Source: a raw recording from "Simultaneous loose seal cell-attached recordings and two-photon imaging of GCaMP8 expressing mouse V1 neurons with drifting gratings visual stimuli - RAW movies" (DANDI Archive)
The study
Mouse V1 layer 2/3 neurons express a calcium sensor from a synapsin-promoter AAV. Lightly anaesthetised mice are imaged by two-photon microscopy while a loose-seal pipette records one neuron's action potentials, to test how quickly and reliably fluorescence reports spikes.

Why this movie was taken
It is one of many such recordings, not chosen for its content. jGCaMP8f brightens as calcium rises. Depth about 122 µm; cell bodies and neuropil. Top: fluorescence, fixed contrast, gamma 0.75. Bottom: dF/F of the same field against each pixel's 25th percentile in this clip, -11.6% (black) to +81.3% (white), dim pixels damped. The recorded putative pyramidal neuron is about 43% from the left and 60% from the top of each panel. Pixels 0.42 µm. Clip 0-32.8 s, 201 frames, each averaging 20 raw frames taken at 122 Hz (about 0.16 s), so faster changes are blurred. Smoothed; no motion or bleaching correction, so movement can mimic dF/F changes. Full-field gratings (1 Hz) were shown to the opposite eye: 45° 0-0.9 s (already running), 90° 2.9-4.9, 135° 6.9-8.9, 315° 10.9-12.9 and 14.9-16.9, 45° 18.9-20.9, 270° 22.9-24.9 and 26.9-28.9, 90° 30.9-32.8 s. Spikes are not displayed.

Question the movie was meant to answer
Does fluorescence change in the recorded neuron, other cells or neuropil, when, and how does it relate to the gratings and the recorded spikes?

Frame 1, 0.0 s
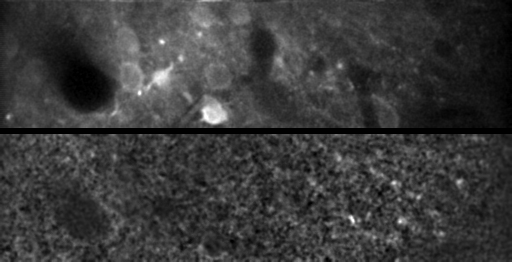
This is a patch of layer 2/3 in mouse visual cortex, where pyramidal cells and interneurons sit in a dense neuropil of dendrites, axons and boutons. When a neuron spikes, voltage-gated channels admit calcium. jGCaMP8f binds it and brightens within milliseconds, then dims as calcium is buffered and pumped out. The gratings test which cells are driven by which orientations, and the pipette supplies the spike times, although neither the spikes nor millisecond kinetics can be read from these averaged frames.

The recorded neuron and several neighbours appear as pale rings because the sensor fills the cytoplasm and is largely kept out of the nucleus. The cell just below it is bright throughout, probably from heavy expression with sensor in the nucleus, so its brightness alone does not mean it is firing. A small bright cell to its left extends processes, but its type is uncertain. The large unlabelled oval is probably a blood vessel.

A 45° grating is already running, yet the recorded soma and the other cell bodies sit near baseline in dF/F. Only a few micrometre-sized spots in the neuropil on the right stand out. They could be active boutons or dendritic segments, but in such dim tissue a single frame cannot exclude noise.

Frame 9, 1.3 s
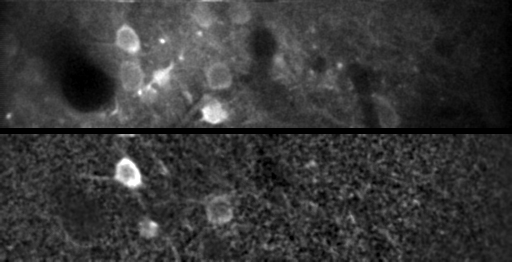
Within about 0.2 s, a small group of neurons fires together, the first clear somatic response. The neuron beside the blood vessel rises most, saturating dF/F, and a process leading from it toward the vessel brightens too. This suggests a burst whose calcium entry extends into a dendrite. The recorded neuron brightens more weakly as a complete ring, by about 25%, just after the pipette logs three spikes at 1.2 s, so its cytoplasmic calcium rose with a very short burst. Whole rings, with stable neighbours, argue against movement.

A thin process near the vessel-side neuron and a small compact body between the two cells began brightening at 1.1 s, before the somata. The overfilled cell below the recorded neuron shows no rise, as expected if its brightness reflects expression.

The 45° grating ended at about 0.9 s, so this may be an offset response or a spontaneous network event under light anaesthesia; one event cannot decide. Some of the earlier neuropil spots persisted across frames, which makes real bouton or dendrite activity more likely than noise.

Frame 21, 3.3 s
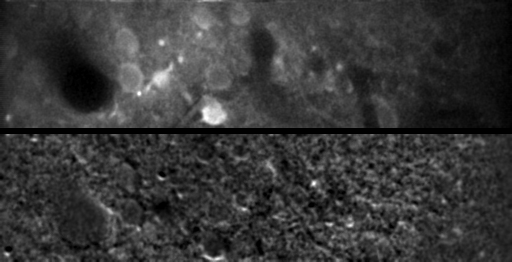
The group event breaks up: each cell follows its own calcium time course, and the recorded neuron has a second, stronger transient. Its first weak ring had nearly gone by 1.6 s. At 1.8 s its ring and a short process were already bright; the soma peaked at about 57% at 2.0 s and was almost back to baseline by 2.6 s. The pipette logs six spikes at 1.8 s against three before the weaker rise, so the larger signal reflects the longer burst. The vessel-side neuron was already decaying then, so the two cells were not locked together.

That neuron changed from a bright ring to a faint filled disc lasting to about 3.0 s. Calcium probably entered the nucleus and cleared more slowly there, acting on the little sensor present.

Both bursts fell in the gap after the 45° grating, 0.3 and 0.9 s after its offset, which fits spontaneous firing or a prolonged offset response. No soma clearly responds in the first 0.4 s of the 90° grating, but the neuropil as a whole has risen by several per cent, probably the start of visual drive. A bouton-sized spot in the right neuropil lit by 2.6 s, before that grating, and persists. The paired bright and dark cell edges at 3.3 s are tissue movement, not calcium.

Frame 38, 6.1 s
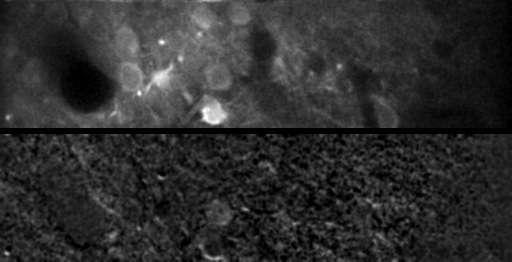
The recorded neuron stays quiet through the 90° grating, then fires again after it ends. Its soma is near baseline from 3.3 to 5.2 s. The pipette logs six spikes at 5.4-5.6 s, starting about 0.5 s after offset, and the whole cytoplasmic ring brightens with them from 5.4 s, peaking near 42% at 5.7 s without the one-sided edge that tissue shift gives the overfilled cell below.

By 6.1 s only a faint filled disc remains, as cytoplasmic calcium is buffered and pumped out while nuclear calcium probably clears more slowly, the pattern seen earlier in the vessel-side neuron. That neighbour does not join in, so this is not a repeat of the group event. All bouts so far came in gaps between gratings, which fits spontaneous firing or an offset response.

During the grating, a compact structure at the left edge flared at 4.6 s and was mostly dimmed by 5.1 s, probably a cut-off neuron's transient. The right neuropil spot outlasted the grating and faded by 6.1 s, arguing against tight stimulus locking.

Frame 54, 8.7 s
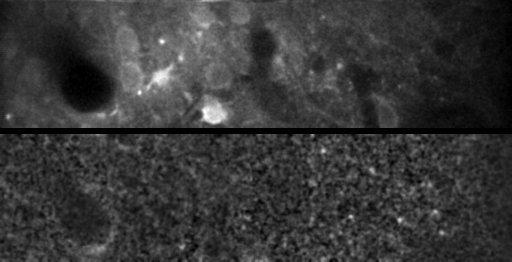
The response to the 135° grating appears in the neuropil rather than in the cell bodies. The recorded neuron finishes clearing calcium from its last bout, its faint disc gone by 6.9 s. Its soma then stays near baseline through most of the grating, and the pipette logs no spikes, so it is silent rather than firing undetected. Its neighbours show no clear bout either.

At onset (6.9 s) the neuropil is quiet. It then brightens across the tissue, near the vessel as well as right of and below the recorded neuron, reaching about 7% at 7.7 s, dipping to about 3% at 8.2 s and recovering to 7% at 8.7 s. The two humps about 1 s apart match the 1 Hz drift, and the rise survives correction for sideways movement while the vessel lumen hardly changes. Visually driven axons and dendrites probably carry it, as in other two-photon recordings, where layer 2/3 neuropil follows moving gratings more reliably than somata do (PMC5519560). One bouton-sized spot in the upper neuropil lights by 7.4 s, peaks near 7.9 s and persists to 8.7 s, when several other points on the right also stand out.

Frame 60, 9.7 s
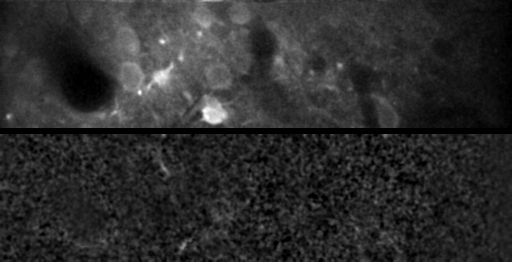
The recorded neuron fires again, and again only after the grating has stopped. Its soma is near baseline until 9.3 s; the pipette logs three spikes at 9.4 s, about 0.5 s after the 135° offset, and the whole cytoplasmic ring is about 23% brighter at 9.5 s. By 9.7 s only a faint disc is left, so calcium from this short burst entered and was largely cleared within about two averaged frames. With the bout at 5.4-5.6 s, this is a second event at a similar delay, which strengthens the offset-response idea, though spontaneous firing in gaps still fits. The neighbouring somata do not join.

A thin process up and to the left brightens faintly from 9.0 s, is strongest at 9.3-9.5 s and fades by 9.7 s. Because it leads the soma, it is probably another cell's dendrite or axon. The neuropil signal falls back to baseline by 9.3-9.5 s, consistent with visually driven input ending.

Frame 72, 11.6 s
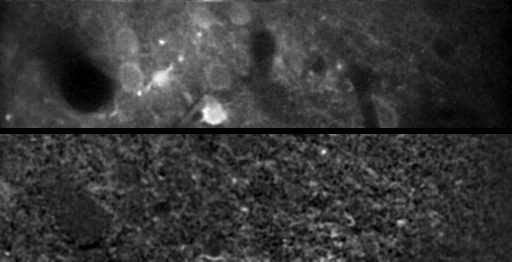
The recorded neuron fires once more before the 315° grating, then falls quiet as the neuropil becomes active. The pipette logs three spikes at 10.5 s; the soma is near baseline at 10.3 s, brightens by about 19% at 10.7 s and is almost back by 11.0 s, a brief load much like that from the three spikes at 9.4 s. This bout came about 1.6 s after the 135° offset and just before the next onset, so a single fixed-delay offset response cannot explain both bouts in this gap; spontaneous firing or a drawn-out offset state could.

After onset at 10.9 s, the neuropil brightens from 11.0 s to about 6%, and by 11.3 s a bouton-sized spot in the upper neuropil is lit in both fluorescence and dF/F, persisting to 11.6 s. It resembles the spot that lit during 135°, as expected of an orientation-tuned axon or dendrite, though one repeat proves little. One-sided edges at the overfilled cell and vessel show tissue movement, but the average neuropil rise remains once that is corrected. By 11.6 s the neuron cut off by the left edge is also brightening faintly; the other somata show no clear response.

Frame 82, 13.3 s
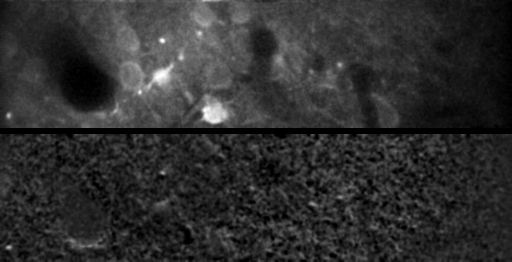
The 315° grating drives the left-edge neuron weakly, while the recorded neuron is silent. The left-edge cell peaks at 11.8 s, about 0.9 s after onset, at roughly 25% above its surroundings, and fades by 12.3 s, with at most a small second bump near 12.6 s. This looks like a short burst during one cycle of the drifting pattern. The recorded soma stays near baseline through the grating and for the first 0.4 s after it, and the pipette logs no spikes.

The average neuropil signal holds near 6% to 12.1 s, falls to 3-4% by 12.3 s and reaches baseline around the end of the grating at 12.9 s. The upper bouton-sized spot is strongest at 12.0 s, when thin processes on the right also stand out, weakens at 12.1 s and is gone by 12.5 s. The tissue shifts over the same interval, as the rim under the overfilled cell gives way to one along the lower edge of the vessel, so individual fine processes are not secure. The average fall survives movement correction, and suggests that tuned input declines during the stimulus. The small bright bodies that rise in dF/F at 12.8 and 13.3 s probably reflect the shift.

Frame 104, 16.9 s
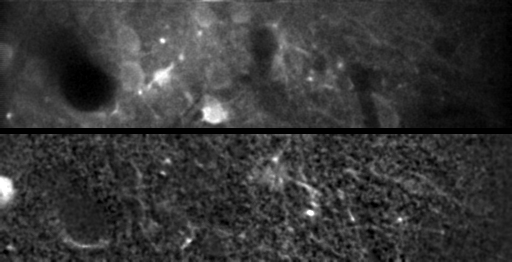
Several cells become active around the second 315° grating while the recorded neuron stays silent. Before onset, a neuron over the upper dark gap fires for the first time in the clip. From 14.1 s its soma, radiating neurites and a long thin process farther right light together, peaking at 14.3 and again at 14.6 s at nearly 50%, with the branches almost cleared in between. The tissue is displaced by a steady amount throughout, so movement does not explain these on-off changes; repeated short bursts do. The cell fires again weakly at 15.6 s and more strongly at 16.9 s.

The neuron cut off by the left edge has two strong bouts during the grating. It is at baseline at 15.3 s, saturates dF/F at 15.6-15.7 s along with a process leading away, dims by 16.4 s and saturates again from 16.6 to 16.9 s. The first peak comes about 0.8 s after onset, as its weaker response to the first 315° grating did, and the second about 1 s later, so drive at the 1 Hz drift rate is likely. The small compact cell near the vessel brightens at 16.1 and 16.6 s, partly in step. Bouton-sized spots in the right neuropil are strongest at 16.9 s. The recorded soma shows no rise and no logged spikes.

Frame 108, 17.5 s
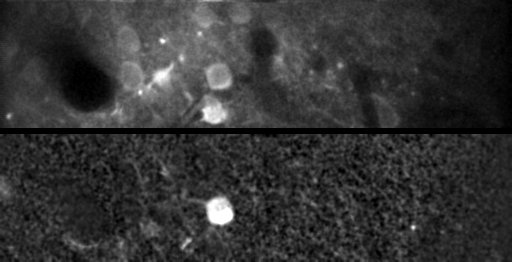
The recorded neuron fires its strongest bout so far, starting just after the second 315° grating ends. The pipette logs its spikes from 17.1 s, about 0.2 s after offset. Its soma has risen only slightly at 17.2 s, but by 17.4 s the cytoplasmic ring saturates dF/F, at nearly 90%, around a dimmer nucleus. By 17.5 s the nucleus has caught up, at about 80%. This lag supports the earlier guess that calcium reaches the nucleus after the cytoplasm. A thin neurite leading from the soma toward the vessel side lights with the ring and is already fainter at 17.5 s, probably because its high surface-to-volume ratio speeds clearance.

This is another bout within a second of an offset, which favours a broad offset response, but none followed the first 315° grating.

The left-edge neuron fades steadily from 16.9 s. The gap neuron's soma and neurites collapse together by 17.1 s, so the loss of fine processes there is its own burst ending rather than a focus change. The small compact cell is still active at 17.2 s. The average neuropil signal declines only gradually, from about 8% at 16.9 s to 2% at 17.5 s, as expected when stimulus drive ends.

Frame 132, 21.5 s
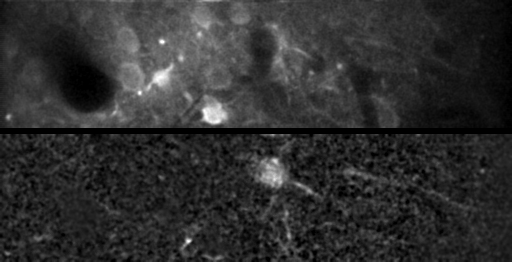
The recorded neuron recovers from its strongest bout and then stays quiet, while two other cells take over. The pipette logs 12 spikes up to 17.9 s, so the first part of the decay overlaps continuing firing; by 18.2 s the soma is a faint disc, nearly gone at 18.9 s, and the nucleus lags behind. A neuron at the upper edge fires one brief burst as this bout ends, jumping by about 50% at 17.9 s and fading by 18.4 s. The recorded soma shows no clear rise during the 45° grating, nor up to 21.5 s, about 0.6 s after its offset.

At 19.0 s, close to grating onset, the gap neuron lights again with its neurites and the long thin process farther right. It repeats at about 19.4-19.5, 19.8 and 20.3 s, is dark by 20.8-21.0 s, and is bright again at 21.5 s. Stable neighbours and branches that rise with the soma make repeated spike bursts the likely cause. The cell fired before, during and after gratings, and at 19.0 s it rose almost too early for visual drive, so its activity is not obviously stimulus-locked.

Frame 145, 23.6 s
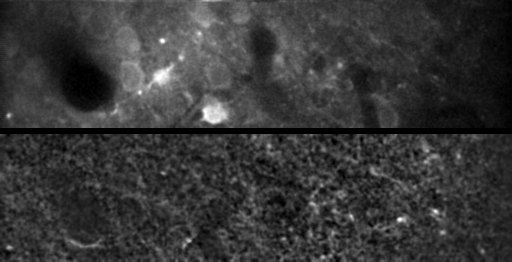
The neuron over the upper dark gap fires in separate bursts between gratings, then falls quiet as the 270° stimulus begins. Its soma and neurites, bright at 21.5 s, nearly vanish at 21.8 s, return with the same branching at 22.0-22.1 s, dim to a faint disc by 22.5 s and light again at 22.6 s. By 23.0 s only a faint disc remains, and it is gone by 23.3 s. Fast calcium entry and clearance fit this, with signal lingering longest in the soma because its larger volume clears more slowly. The surrounding tissue and the edges of the overfilled cell hardly change through these cycles, so movement is an unlikely cause.

After onset at 22.9 s, the neuropil brightens from 23.3 s, by about 7% at 23.6 s after correction for movement, and several bouton-sized spots stand out on the right. Visually driven axons and dendrites are the likely source. The recorded soma shows no obvious transient, although the pipette logs single spikes at 21.6 and 22.8 s. These leave rises of only about 4-6%, close to the noise, so one spike is easily missed in these averaged frames.

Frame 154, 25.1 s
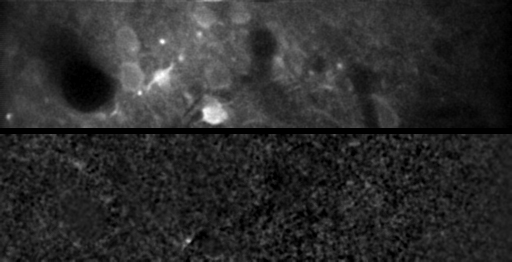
The neuropil response to the 270° grating peaks early, dips and partly returns before the stimulus ends, while the cell bodies show no clear response. The average signal reaches about 8% at 23.8 s, falls to 3% at 24.1-24.3 s, recovers to 6% at 24.4 s and is back below baseline by 25.1 s. The early peak at about 0.9 s after onset, then a dip and a smaller second hump, could reflect drive by successive cycles of the 1 Hz pattern together with some adaptation. This course remains after correction for movement, so a real rise and fall in axonal and dendritic calcium is likely.

Individual structures are less secure. At 23.9 s a thin branching process and several bouton-sized spots on the right are at their strongest, and by 24.1 s the process has almost vanished, but such fine structures could also move out of focus. One spot lingers faintly until 24.9 s.

The recorded soma shows no rise during the grating and the pipette logs no spikes. Only 0.2 s has passed since its offset, too early to judge an offset response.

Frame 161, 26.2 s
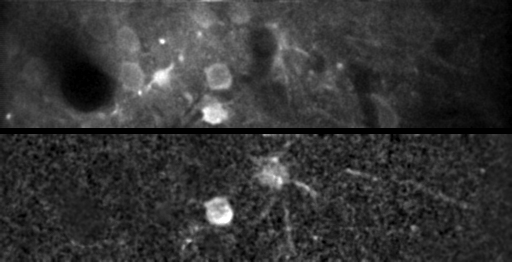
Two neurons become active in the gap after the 270° grating, and the recorded cell joins second. Both are quiet through 25.6 s. The neuron at the upper dark gap begins to rise at 25.7 s and by 25.9 s has lit with the same radiating neurites as before, together with the long thin process farther right, probably as its spikes raise calcium in soma and dendrites. It holds at 26.1 s and is brighter at 26.2 s, which suggests renewed calcium entry.

The pipette logs the recorded neuron's spikes from 25.9 s. Its soma has barely risen then, is a ring around a darker nucleus at 26.1 s and is near-saturated with a filling nucleus at 26.2 s. Calcium is therefore still building as spikes accumulate, and the stable overfilled neighbour argues against movement.

This bout begins about 1.0 s after offset, later than the 0.2-0.5 s delays of most earlier ones, so the response, if offset-related, has no fixed delay. A spontaneous network state could recruit both cells, but the gap neuron fired repeatedly at 14.1-14.9 s with the recorded cell silent, so they are not tightly coupled.

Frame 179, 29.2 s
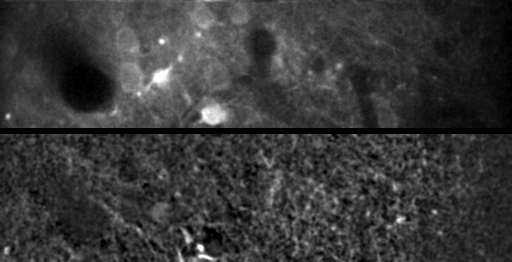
The recorded neuron clears its calcium and is silent during the second 270° grating, but the gap neuron keeps firing into it. The pipette logs ten spikes ending at 26.5 s, and the recorded soma falls from near saturation at 26.2 s to a faint disc at 26.7 s and close to baseline by 27.2 s. The gap neuron dims at 26.7 s, with its neurites gone, then rises again to 27.1 s and is brightest at 27.4 s, about 0.5 s into the grating, with its nearest neurite faintly visible. That return means renewed calcium entry rather than slow clearance. It has nearly faded by 27.9 s.

The neuropil responds again to 270°. Its average rises from about -3% at 26.6 s to 7% at 27.4 s, with a second hump near 6% at 28.2 s. The response is briefer than before, but its pattern of bright patches resembles the first 270° response more than any other, so tuned input is plausible.

By 28.7 s the overfilled cell has paired bright and dark edges and the tissue has shifted, so individual processes and spots at 28.7-29.2 s are not secure. The average neuropil signal nevertheless climbs to 9% at 29.2 s, 0.3 s after offset, which may be an offset response.

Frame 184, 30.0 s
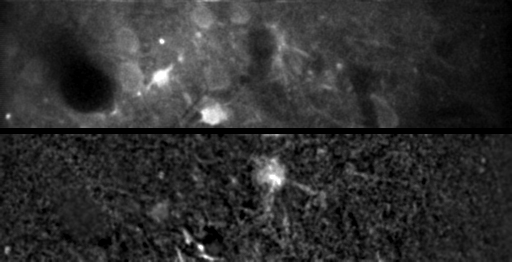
The recorded neuron fires weakly about half a second after the 270° grating, and the gap neuron follows. The pipette logs two spikes at 29.4 s, 0.5 s after offset, and the recorded soma brightens by only about 10% over its surroundings, so the transient is barely visible in dF/F. It coincides with a neuropil peak of 7-9% at 29.2-29.4 s that is gone by 30.0 s, which suggests that a wider offset-related or network input reached the tissue.

The gap neuron shows only a faint streak up to 29.5 s. At 29.7 s its soma and neurites begin to light, and by 29.8 s the whole cell is near 50% in dF/F, with at least three neurites and the long thin process farther right. By 30.0 s the neurites have dimmed sharply while the soma stays bright, as expected if thin branches clear calcium faster. A short burst is probable.

The edges at the overfilled cell stay displaced but barely change, so sideways movement does not explain this rise. The long process has risen and fallen with this cell's nearer neurites in every burst, so it is probably one of its dendrites, although no connection is visible.

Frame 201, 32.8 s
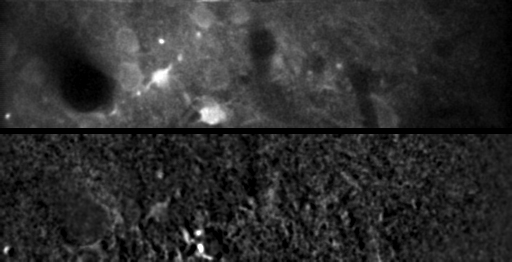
The neuron over the upper dark gap fires a second bout that begins before the last 90° grating, then falls quiet. Its soma has faded by 30.3 s, rises from 30.5 s, and by 30.8 s the whole cell is bright with the same branches, still before onset at 30.9 s. The spikes therefore cannot have been triggered by this stimulus. Soma and branches remain bright at 31.0 s; by 31.2-31.5 s the branches have nearly cleared while the soma is still bright, and only a faint trace remains from 31.8 s.

The neuropil rises from about 0% at 31.0 s to 8% at 31.7 s, holds near 6% to 32.3 s and falls back by 32.8 s. The tissue also shifts from 31.7 s, but the average rise remains after correction for it, so visually driven axons and dendrites are likely.

The recorded neuron fires one logged spike at 30.5 s, with a rise of only a few per cent, and none during the grating. All 48 of its spikes in this clip fell between gratings, in seven of the eight gaps, the first in each coming 0.2-1.0 s after offset. This suggests either that gratings suppress it, perhaps through inhibition, or that grating offset excites it with variable delay; chance in so few cycles cannot be fully excluded.

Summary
Spikes admit calcium through voltage-gated channels. jGCaMP8f in the cytoplasm brightens as it binds that calcium, then dims as calcium is buffered and pumped out. This layer 2/3 patch showed sparse, brief and mostly uncoordinated somatic transients over a neuropil that rose with the gratings. A small group that included the vessel-side neuron brightened together at 1.3 s. The recorded neuron joined weakly, then brightened at 1.8-2.0, 5.4-5.7, 9.5, 10.5-10.7, 17.4-17.5, 26.1-26.2 and, faintly, 29.4 s, always between gratings. Most of each rise cleared within about a second. A left-edge neuron was active only during gratings, at 4.6, weakly at 11.8, and strongly at 15.7 and 16.7-16.9 s. A neuron at the upper dark gap was quiet until 14.1 s, then lit repeatedly with its neurites at 14.1-14.9, 15.6, 16.9, 19.0-20.7, 21.2-22.8, 25.7-27.6 and 29.7-31.5 s, in gratings and gaps alike. A small compact cell was active at 1.3 and 16.1-17.9 s and an upper-edge cell at 17.9 s. The average neuropil signal rose by about 2-7% during gratings even after correction for movement. The overfilled cell showed no convincing transient; its edges at 32.8 s reflect displacement.

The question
Fluorescence clearly changes in the recorded neuron, several other cells and the neuropil. The recorded neuron's changes follow its logged spikes. Every bout of two or more spikes gave a visible or measurable rise in the same or next averaged frame: two spikes gave about 10%, three 16-23%, six 38-44%, ten about 60% and twelve about 80%. Single spikes at 21.6, 22.8 and 30.5 s gave 3-6%, near the noise of about 2%, so they would not be reliably detected here. All 48 spikes fell between gratings, in seven of eight gaps, with the first in each 0.2-1.0 s after offset; only the gap after the first 315° grating was silent. The left-edge neuron responded to both 315° gratings about 0.8-0.9 s after onset, with a second strong bout 1 s later in the second, as expected of drive at the 1 Hz drift rate. The gap neuron was not locked to gratings. The neuropil responded to gratings generally, as in earlier work (PMC5519560), and its pattern was most alike for the two 270° gratings, but orientation tuning remains unresolved with so few repeats.

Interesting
1. The recorded neuron fired only in gaps between gratings, which fill about half the clip, while the surrounding neuropil rose during them. Inhibition during stimulation, or an offset response with variable delay, could explain this. Confidence is moderate: moving the spike train at random in time keeps every spike out of the gratings in only about 3% of cases, but there are just eight gaps. Many repeats with blank trials and varied gap lengths would separate the two; silencing interneurons would test the mechanism.

2. At 17.4-17.5 s the recorded cell's cytoplasm brightened before its nucleus, and at 26.1-26.2 s its nucleus again filled late and cleared late. Calcium probably enters the nucleus with a delay, which might matter for activity-dependent transcription. Confidence is moderate, because out-of-focus cytoplasm contaminates the nuclear signal, and jGCaMP8f itself decays more slowly after many spikes (PMC12045362). Unaveraged frames and a nucleus-targeted sensor would test it.

3. The gap neuron is barely visible at rest, yet from 14.1 s its soma, neurites and a long process light together again and again, often only 0.3-0.5 s apart, and the neurites dim first (14.4, 30.0, 31.2 s). Low resting calcium, repeated bursting and faster dendritic clearance could explain this. Confidence is moderate to high that these are calcium signals, because the surrounding tissue stays steady through the cycles; why it was silent for the first 14 s is unknown. A calcium-independent red label and volumetric imaging would exclude a slow focal change.

